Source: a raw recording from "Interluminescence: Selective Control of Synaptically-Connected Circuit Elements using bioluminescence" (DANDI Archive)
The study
The authors ask whether light made by a luciferase released from presynaptic neurons can activate an opsin in their postsynaptic partners. Six PV-Cre mice under isoflurane, three with an excitatory opsin in cortical parvalbumin interneurons and three without, were given the luciferin coelenterazine during light imaging and electrode recording.

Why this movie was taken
It is one recording of the collection, from an opsin-negative control (male, 126 days old). Thalamic neurons projecting to barrel cortex express vesicle-targeted slow-burn Gaussia luciferase. One grey panel shows barrel cortex through a saline-covered craniotomy with a recording electrode inserted; no structure is labelled. There is no excitation light: brightness is light emitted as coelenterazine is oxidised, not calcium or voltage, and single cells are not resolved. The electrode data are not shown. Raw imaging was 1 frame per s; each movie frame averages 8, so 150 frames span 0 to 1192 s, about 8 s apart. Infusion into the well is logged from 76 to 196 s, but these times are only approximate. Excerpt of a longer recording; bright specks replaced, 1 px smoothing, fixed contrast, gamma 0.8, no motion correction. Scale not recorded; the picture may be rotated or mirrored.

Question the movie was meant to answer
Does emitted light change around coelenterazine infusion, and if so when, where and for how long?

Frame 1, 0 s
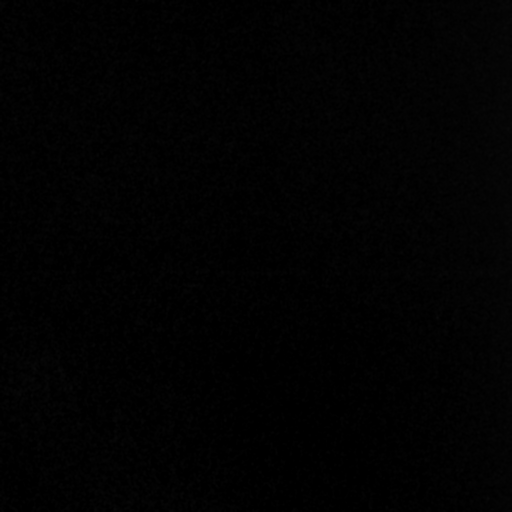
Thalamic relay neurons send axons into barrel cortex, where their terminals release glutamate onto excitatory cells and onto parvalbumin interneurons, which provide fast feedforward inhibition. In this mouse those neurons also carry a slow-burn Gaussia luciferase targeted to synaptic vesicles, so the enzyme should sit in presynaptic terminals and reach the cleft when vesicles fuse. It makes light only while oxidising coelenterazine with oxygen and needs no ATP, so emission depends on how much active enzyme the substrate can reach, and only partly on release. Because the parvalbumin cells here lack the opsin, any light should have no opsin-bearing partner to drive; the animal tests whether substrate and light alone alter the cortex. The infusion will show whether coelenterazine in the saline well reaches enzyme in the tissue, and how long the reaction lasts.

At present the luciferase has little or no substrate, about 76 s before the approximate logged start of infusion. The cortex is essentially dark, and only 16-fold brightening brings out grain near the camera's noise floor. The smooth glow along one edge is probably stray light or sensor background, since it follows no tissue structure. A weaker patch near the opposite edge could be the same, or slight residual emission; one frame cannot separate them.

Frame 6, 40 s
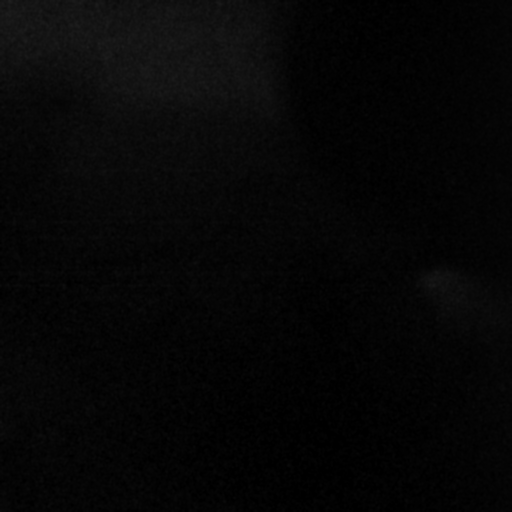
Light first rises above background at about 32 s, as a faint diffuse lift, and by 40 s it is clearly stronger over part of the field, though only 10-fold brightening shows it well. If this is luciferase emission, coelenterazine has begun to meet enzyme some 40 s before the logged start, which is possible because the log is approximate. The pattern argues for caution: the brightest zone ends at fairly straight, abrupt borders beside a dark area, and a separate tapered patch lights up near the opposite edge. Thalamic terminals spread through scattering cortex should give softer limits, so stray light, or glow reflected and shadowed by the electrode or well, is a strong alternative. Emission that grows and then decays over minutes would favour the enzyme reaction; abrupt loss would favour stray light.

The weak patch noted at 0 s stays in place through 24 s, so it is a steady source rather than noise, but its origin remains unknown.

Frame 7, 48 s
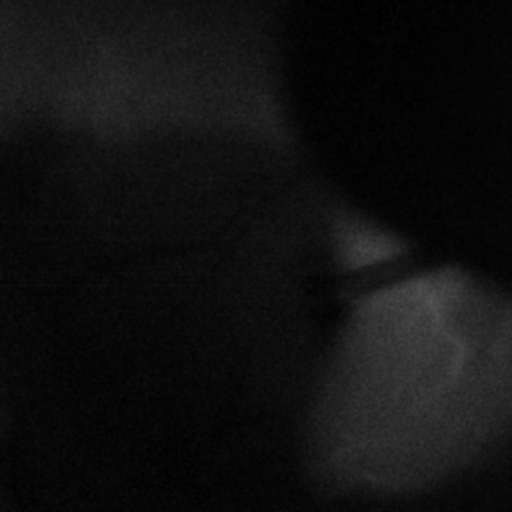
Light now comes from a large rounded area that was nearly dark 8 s ago, apart from the tapered patch at 40 s, which lay near its upper end. If this area is exposed cortex, coelenterazine may have been carried across it by bulk flow in the saline and begun reacting with luciferase in the most superficial tissue or released into the fluid. Diffusion alone would be too slow to cover such an area in 8 s. Substrate oxidising without enzyme could add a weak glow.

A straight dark band separates this area from a smaller bright wedge, probably the electrode or its shadow blocking light. Straight borders alone therefore do not rule out emission, as I implied at 40 s. However, the separate zone near the opposite edge brightens too, and the thin bent bright line resembles a reflecting surface or fluid edge more than a blood-filled vessel, which should absorb light. Stray light during handling of the well remains at least as likely as terminal emission; persistence will help decide.

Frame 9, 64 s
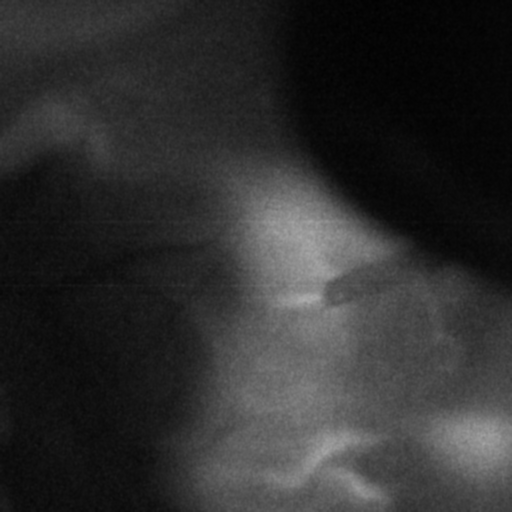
Luciferase is now probably oxidising coelenterazine over a growing part of the exposed cortex. From 48 to 64 s the glow strengthens and its margin moves past the electrode tip into formerly dark territory, with the brightest zone beside the shaft. Such a spreading front fits substrate carried by saline and entering superficial tissue better than a fixed stray source, so I now rank stray light lower than at 48 s. Much of the light must arise behind the electrode, because the shaft and blunt tip stand out in silhouette. The logged start of 76 s therefore looks late.

Ahead of the front, a thin dark line with a hint of a fork crosses faintly lit cortex, about 12% darker than its surroundings at 56 s. A blood-filled pial vessel would look like this against light from the tissue beneath, though a fold is possible. By 64 s the front hides the end nearest the electrode, so part of the advancing glow probably lies in fluid above the surface.

Emission is uneven: a forked bright line appears by 56 s and a separate patch by 64 s. These may mark substrate collecting along folds or surface vessels, or reflections. Nothing here yet separates enzyme in the cleft from enzyme leaked into the fluid, or from weak enzyme-free oxidation.

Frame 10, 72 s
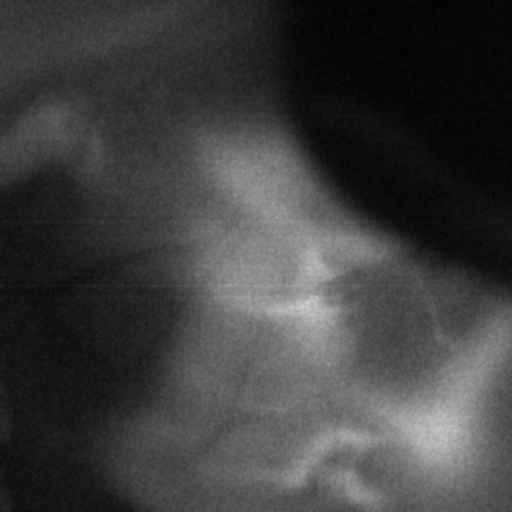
The light now appears to come partly from moving, substrate-bearing saline rather than only from fixed thalamic terminals. Over these 8 s the glow spreads past the electrode tip into darker territory, but it also weakens where it was strongest beside the shaft. The isolated patch becomes a branched band with its brightest part displaced, leaving its former outer side dimmer. The slow-burn luciferase is known for prolonged emission, so stationary enzyme that kept its substrate should not fade this fast. Mixing currents probably redistribute coelenterazine, or carry glowing fluid in which leaked enzyme or enzyme-free oxidation makes light.

The forked line largely keeps its place, as a tissue fold or surface feature would, though trapped substrate and reflection both remain possible. The electrode tip has lost its clean silhouette amid brighter surroundings, so my 64 s claim that much of the light must arise behind it was too strong: some may now come from fluid around or in front of it. This pattern cannot yet be read as a map of synaptic release.

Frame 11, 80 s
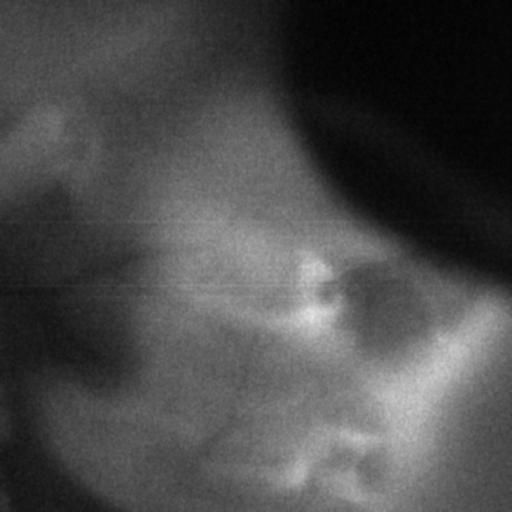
Coelenterazine is probably still being mixed across the exposed cortex, so the luciferase reaction, or glowing fluid, is becoming more widespread and less concentrated. The plume beside the shaft at 72 s evens out into haze, emission advances into dark territory on the side away from the electrode, and a compact bright patch is drawn out into a long band within 8 s, which bulk flow can do and diffusion through tissue cannot. The haze also meets a smooth, curved dark limit. Because the electrode shaft runs into the darkness beyond it, that limit is more likely hardware carrying the electrode and blocking the view than the craniotomy margin.

Two bright spots flank the electrode tip, where pierced tissue may leak luciferase or admit substrate, although the tip could also reflect light. Behind the tip, a rounded pocket looks dark mainly because its surroundings have brightened. Its own emission has risen only slightly since 56 s, as expected of fluid that fresh substrate has not entered. The thin dark line persists but is fainter than at 56 s, which fits a vessel increasingly covered by glowing fluid, though a fold remains possible. Fixed tissue emission and moving fluid probably overlap here, so release from thalamic terminals still cannot be isolated.

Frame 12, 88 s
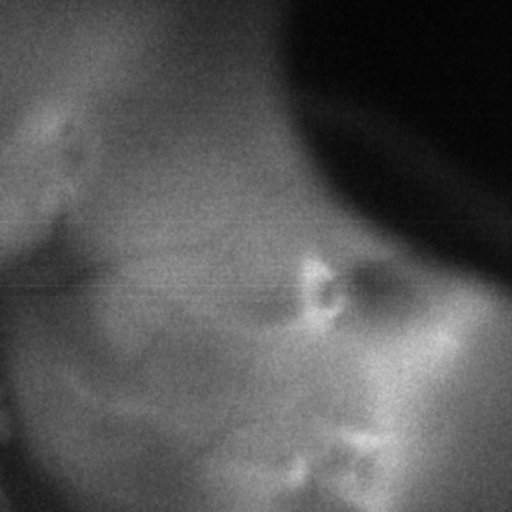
Coelenterazine is probably still being stirred into parts of the well that lacked it, so glowing fluid, newly supplied luciferase, or both now produce light across most of the exposed area. The large dark territory at 80 s fills from more than one side within 8 s, leaving a narrowing wedge. Most of the rounded pocket gains about half its light again, so it was probably fluid short of substrate. Such fast, uneven filling fits convection; diffusion to buried thalamic terminals would be slower and smoother. A remnant along the line of the electrode shaft does not brighten, so there the shaft itself probably blocks light.

Meanwhile the streak leading to the bright spots fades, although the spots hold their place at the electrode tip. Emission that stays put while nearby fluid changes suggests a local source or trap, perhaps tissue injured by insertion, though reflection remains possible. The smooth curved limit has not moved while emission evened out beside it, supporting a physical edge. The thin dark line is now only partly traceable, probably because glowing fluid has spread over it; this does not count against the vessel I suggested, since the same line was plain at 56 s.

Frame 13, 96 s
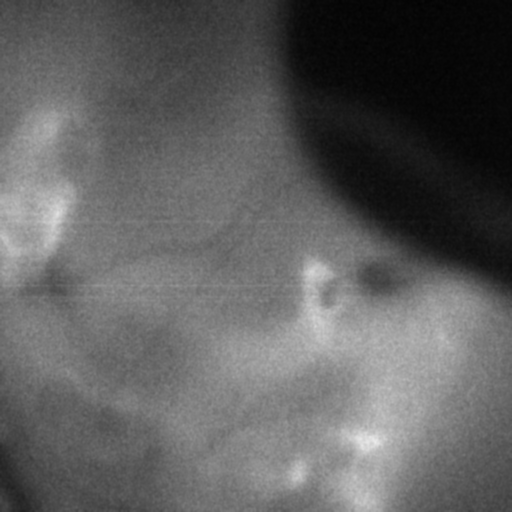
Coelenterazine has probably now reached nearly all of the exposed area, so luciferase in superficial tissue, glowing fluid, or both emit almost everywhere inside the curved limit. The dark wedge left at 88 s fills within 8 s except for a small remnant, and a sharply edged bright patch appears beside it while the glow between that patch and the electrode dims slightly and evens out. This fast local gain beside a mild loss again fits convection delivering a concentrated plume, rather than a burst of release from thalamic terminals.

As the haze evens out, the thin, curved dark line can again be followed across the centre, along the course it showed at 48 to 64 s. Reappearing in the same place fits a fixed structure such as a pial vessel whose blood absorbs light from beneath, so some emission probably does come from cortex, although a fold remains possible. The rounded dark pocket contracts to a compact core lying along the electrode shaft, while the fluid around it brightens. That core is therefore probably the shaft blocking light, and not blood or fluid short of substrate.

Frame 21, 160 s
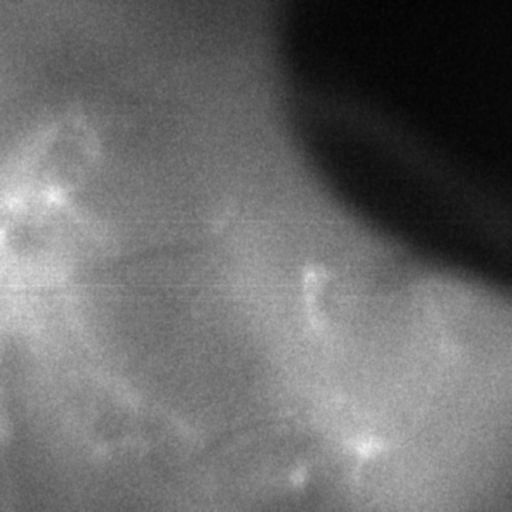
Luciferase emission, fluid glow or both have moved from rapid spread to a sustained phase, probably because infused coelenterazine roughly keeps pace with its oxidation. The remaining dark margin opposite the curved limit largely fills by 120 s. After that, overall light changes little to 160 s, though broad areas still brighten and dim as mixing continues, and the centre becomes somewhat darker than its flanks.

A fixed pattern now emerges beneath the moving haze. A slanting band sharpens by 120 s and keeps its course, as tissue or a surface fold holding substrate would, and the bright spots at the electrode tip also stay in place. The thin dark line persists, further supporting a pial vessel, but by 160 s glow obscures its end nearest the curved limit, probably from fluid above it.

The dark core along the electrode shaft has almost vanished. If the electrode has not moved, glowing fluid now lies between it and the camera, so much of the haze probably arises above the cortex. Such slow persistence fits ongoing enzymatic emission, but still does not identify synaptic release.

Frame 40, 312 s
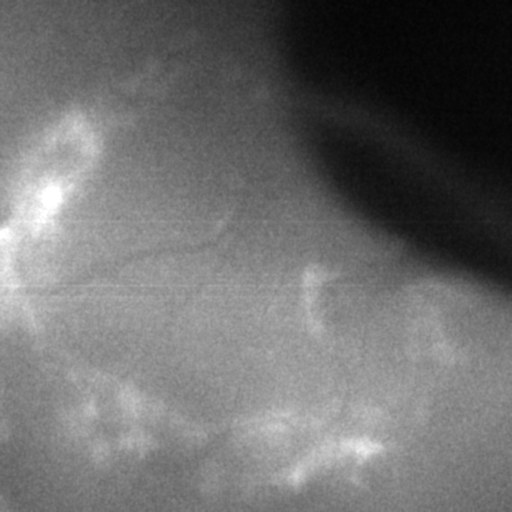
Luciferase emission is probably becoming more tied to tissue as coelenterazine soaks into fixed sites. Total light climbs only about 7% above its 160 s level and peaks near 248 s, roughly 50 s after the logged infusion end, as residual substrate and slow-burn luciferase would allow. A broad band of haze drifts slowly across the exposed area, so mixing weakens but continues. It fills the darker centre by about 272 s, and the central haze then begins to fall.

The loop and its bright spot brighten in place from 184 s, while the two spots on the far side of the exposed area join into one band and a lobed patch emerges between these regions. Over about 150 s, small molecules can diffuse a few hundred micrometres, so substrate reaching deeper enzyme is plausible. These sites gain light while some nearby haze fades, so simple reflection is unlikely for them. They could mark dense terminals, but leaked enzyme or damaged, more permeable surface would look similar.

The thin dark line stays faint, only about 4% darker than its surroundings. Glowing fluid probably still covers it, so the case for a pial vessel is neither stronger nor weaker. Emission after the infusion does not show synaptic release.

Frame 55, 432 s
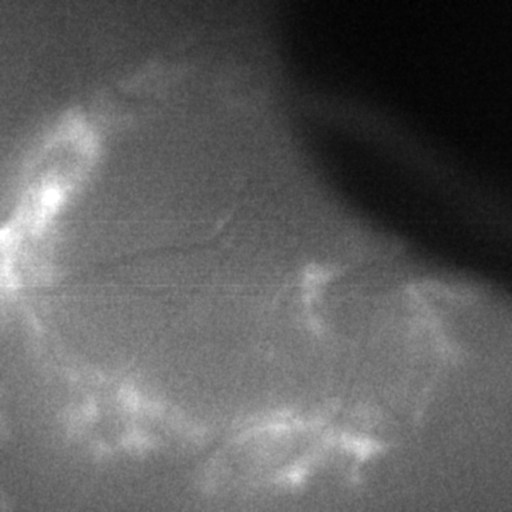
Coelenterazine in the overlying saline is probably running down, as luciferase and enzyme-free oxidation consume it and little arrives to replace it, while fixed sites keep emitting. The central haze falls smoothly throughout, losing about 27% between 312 and 432 s, without the rapid shifts of earlier mixing. The loop and other fixed sites lose only about 9%. The slanting band and lobed patch gain definition, and a chevron-shaped patch sharpens beside the curved limit as haze thins. The electrode shaft also begins to reappear as a dark band, as expected if glowing fluid had veiled it. Slow-burn luciferase holding local substrate could sustain these sites.

The sites now form a broken ring around a dimmer centre, perhaps the cut margin of bone or dura, where damaged tissue admits substrate or traps leaked enzyme. Other mice in this study also show bright patches around the exposure's margin, which favours an effect of the opening over a map of terminals. Their fine detail suggests shallow sources. That argues against axons from the ventral posteromedial nucleus, densest in layer 4, but not against axons from the posterior medial nucleus, which are dense in layer 1 (PMC6924959); the labelled nucleus is not stated. The thin dark line continues into a short bright segment, so a fold remains a serious alternative to a pial vessel.

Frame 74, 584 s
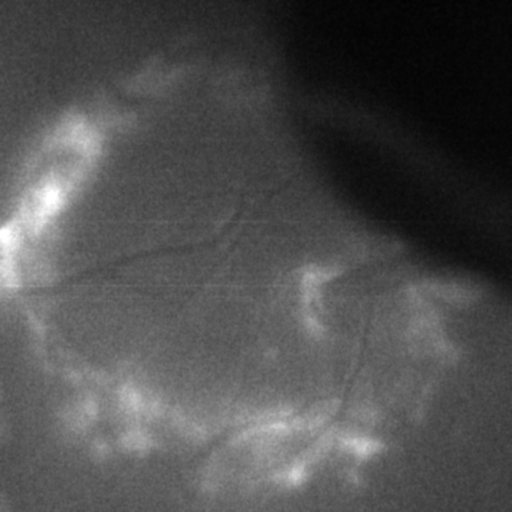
Cortical tissue probably now supplies a larger share of the remaining light, as coelenterazine runs down faster in the saline than at sites where luciferase still holds substrate. The central haze fades slowly between 432 and 584 s, while the loop and much of the broken ring stay bright and fixed, so emission is decaying over minutes rather than ending with the logged infusion.

The thin dark line sharpens and lengthens at both ends as the glow weakens, and a second, gently winding one emerges between the chevron-shaped patch and the far side of the ring. These are probably pial vessels whose blood absorbs light from below, unmasked as fluid glow above them declines, though a clearer view through settling saline could help. The short bright segment largely gives way to dark line, so the fold I favoured more at 432 s is now less likely. Light from beneath vessels supports cortical emission, possibly including thalamic terminals, but cannot show that vesicle release produces it.

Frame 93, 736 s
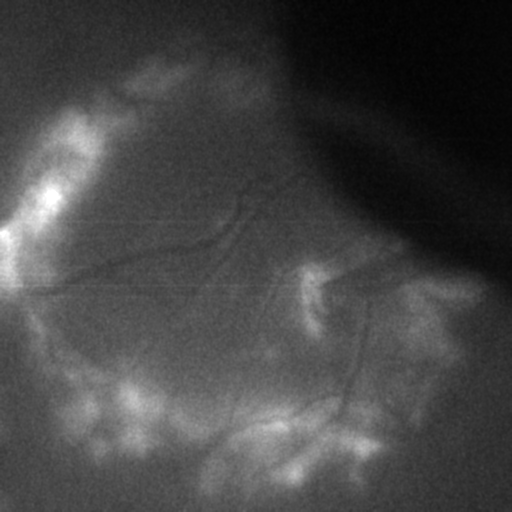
Coelenterazine in the saline is probably still running down, while luciferase at fixed sites holds or receives enough substrate to keep reacting. Between 584 and 736 s the diffuse glow falls by about a quarter outside the broken ring, where the light more likely comes from fluid or scatter than from exposed cortex, and by about 16% in the centre. The loop loses only about 3% and the brighter parts of the ring about 8%. The chevron-shaped patch dims nearly as much as the centre, so more of its apparent light may have come from haze above it. With no sudden gains or losses, this looks like gradual depletion without renewed mixing.

As the haze thins, the main dark line can be followed farther toward the electrode's dark area and appears to fork, on the course it had before haze covered it at 64 s. Faint finer lines emerge beside it and near the chevron, and the electrode shaft also stands out more. A branching network that fades under glow and returns in place strengthens the case for pial vessels absorbing light from cortex below. However, a slight bright flank remains along the main line, so folded dura or membrane is not excluded. Persistence this long shows lasting chemistry, not continued vesicle release by thalamic terminals.

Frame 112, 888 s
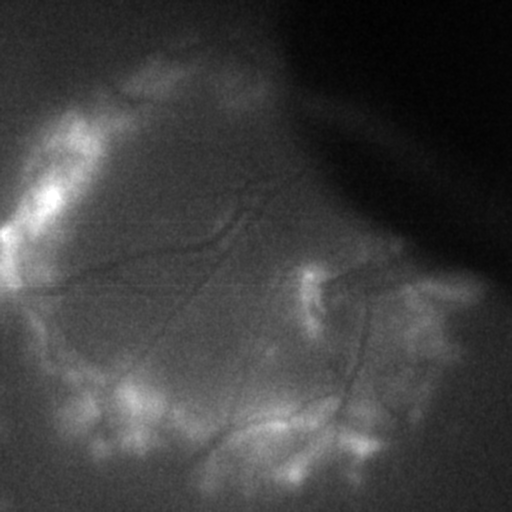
Coelenterazine is probably still declining without renewed mixing, so luciferase emission fades slowly between 736 and 888 s. The diffuse glow falls most clearly outside the broken ring, while the loop, chevron-shaped patch and ring dim only slightly and stay in place. Light therefore persists about 11 min beyond the logged infusion end, as expected if these sites retain both enzyme and substrate. This still shows lasting chemistry rather than continuing vesicle release.

The fork near the electrode's dark area sharpens, and a fine, nearly straight dark line can now be followed from it across the exposed area toward the ring. Their contrast rises gradually as the haze falls, and the main line with its fork was already traceable at 48 s, so these structures were probably present all along and thinning fluid glow accounts for most of their emergence. Small differences between moments could come from local brain movement. The branching supports blood-filled pial vessels over emitting cortex, but the straightness of the fine line and the remaining bright flank along the main line keep a membrane crease possible.

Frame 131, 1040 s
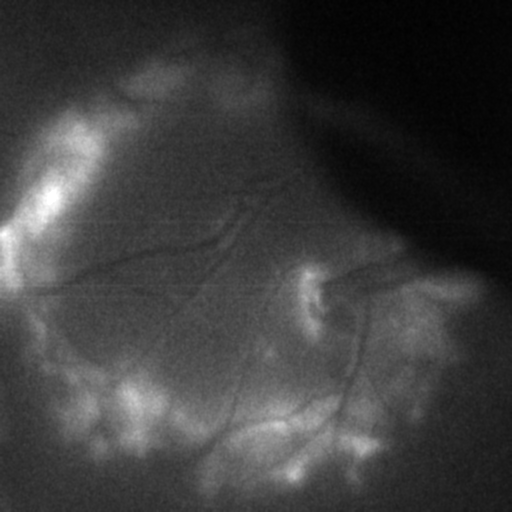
Luciferase at the fixed sites has almost levelled off: from 888 to 1040 s the loop and ring lose about 1%, and the central haze about 6%. The glow outside the broken ring still falls by nearly a fifth, so the free pool of coelenterazine, or luciferase in the fluid, is probably still running down. Some substrate therefore probably still reaches active enzyme at these sites about 14 min after the logged infusion end, perhaps from a small reserve in tissue. No local flash or spreading front marks a burst of release from thalamic terminals, though 8 s averages would hide brief ones.

The winding dark line continues into the broken ring, and another, clearer by 1040 s, cuts between its bright patches. If these are blood-filled pial or dural vessels, at least part of the ring emits from beneath them, so the cut bone margin I suggested at 432 s cannot explain all of it; superficial cortex or membrane fits better. The winding line's pale flank still leaves a crease possible. The lines gain a little more contrast over this interval, as continued thinning of overlying glow would produce.

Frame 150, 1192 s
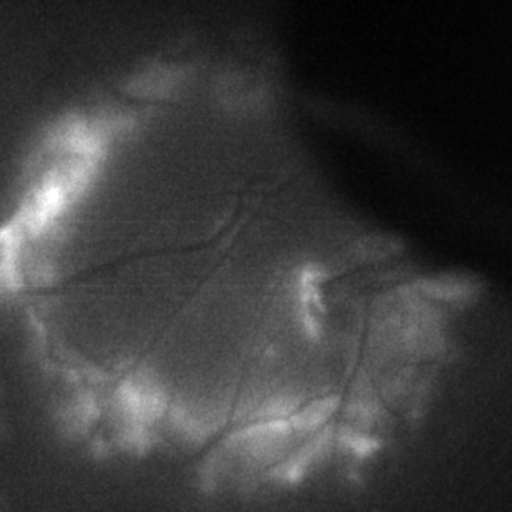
Luciferase probably continues at a low, nearly steady rate at the fixed sites: the loop, ring and the site at the electrode tip change by no more than about 1% from 1040 to 1192 s, about 19 min after light first rose and 16 to 17 min after the logged infusion end. The central haze loses about 4%, whereas glow outside the ring still falls by about 14%, so fluid or scattered light is still declining. Remaining coelenterazine and slow-burn enzyme could sustain this, but the movie cannot show that terminals are still releasing vesicles.

The dark lines, their fine curved branches over the bright patches and the nearly straight line reaching the ring's lobed patch all keep their courses. A branching network that interrupts emission and returned in place as the haze cleared favours blood-filled pial vessels over a membrane crease.

One compact bright site lies at the end of a tapered dark band, on the course of the electrode shaft that stood in silhouette at 48 to 64 s, so it marks the electrode tip. Damaged tissue there may leak luciferase or admit substrate, a guess that would make brightness a poor guide to terminal density.

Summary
Thalamic relay neurons supply barrel cortex with terminals whose vesicles carry luciferase. Light appears when that enzyme oxidises coelenterazine, so it reports enzyme and substrate together, not release alone. The field was almost dark at 0 s. Light rose from about 32 s, and between 48 and 96 s it spread over the exposed area in plumes that shifted within 8 s, as expected of substrate carried by saline. This glow soon veiled a dark surface line and then the electrode shaft, so much of it probably lay in fluid above the cortex. By 160 s a broad, uneven glow was sustained, and total light peaked near 248 s. Fixed sites brightened from 184 to 312 s, consistent with substrate entering superficial tissue. The central haze fell from about 272 s onward, leaving a bright broken ring around a dimmer centre, clear by 584 s, while the electrode and dark branching lines, probably blood-filled surface vessels, came back into view. The fixed sites changed little after about 888 s, while glow outside the ring was still fading at 1192 s. Nothing seen isolates vesicle release.

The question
Yes, emitted light changes strongly around infusion, and the movie answers this clearly for timing but only partly for place and source. Light was near background at 0 s, rose from about 32 s, about 44 s before the approximate logged start, and filled most of the exposed area by 96 s. It peaked near 248 s, about 50 s after the logged end, then fell to just under half of that peak by 1192 s and became concentrated in the broken ring and a compact site at the electrode tip. It was still present at 1192 s, so it lasted at least 19 min and its end was not recorded. The early glow probably includes much fluid; the late fixed sites fit superficial tissue. Without a vehicle or luciferase-negative comparison, enzyme-free oxidation, leaked enzyme and terminal emission cannot be separated.

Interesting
1. The broken ring outlasts the central haze. It could mark damaged or permeable membrane at the exposure's margin, retained enzyme, or uneven expression. Bright patches around the margin in other mice of the study favour an effect of the opening. The pattern is clear, its cause uncertain. Post-mortem luciferase staining, and dye permeability mapped against the ring, would separate these.

2. A compact bright site sits at the electrode tip from about 72 s and is nearly steady after 736 s. An opsin-positive mouse of the study has a similar one. Local injury may admit substrate or leak enzyme. I am confident of the position, less of the cause. Imaging before and after insertion, or moving the electrode, would test it.

3. The main dark line is about 12% darker than its surroundings at 56 s, about 4% from 160 to 312 s, and about 12% again at 1192 s. A vessel whose blood absorbs light from beneath, covered for a time by glowing fluid, would do this. If its absorption stayed constant, most of the light there around 312 s came from above it. A membrane crease remains possible for the pale-flanked line, although another control mouse shows pale flanks along a clear vessel tree. If the lines are vessels, blood volume could alter measured light without any change in luciferase activity. Registering them to a green reflectance image, then changing inhaled carbon dioxide while tracking reflectance and emission, would test both.

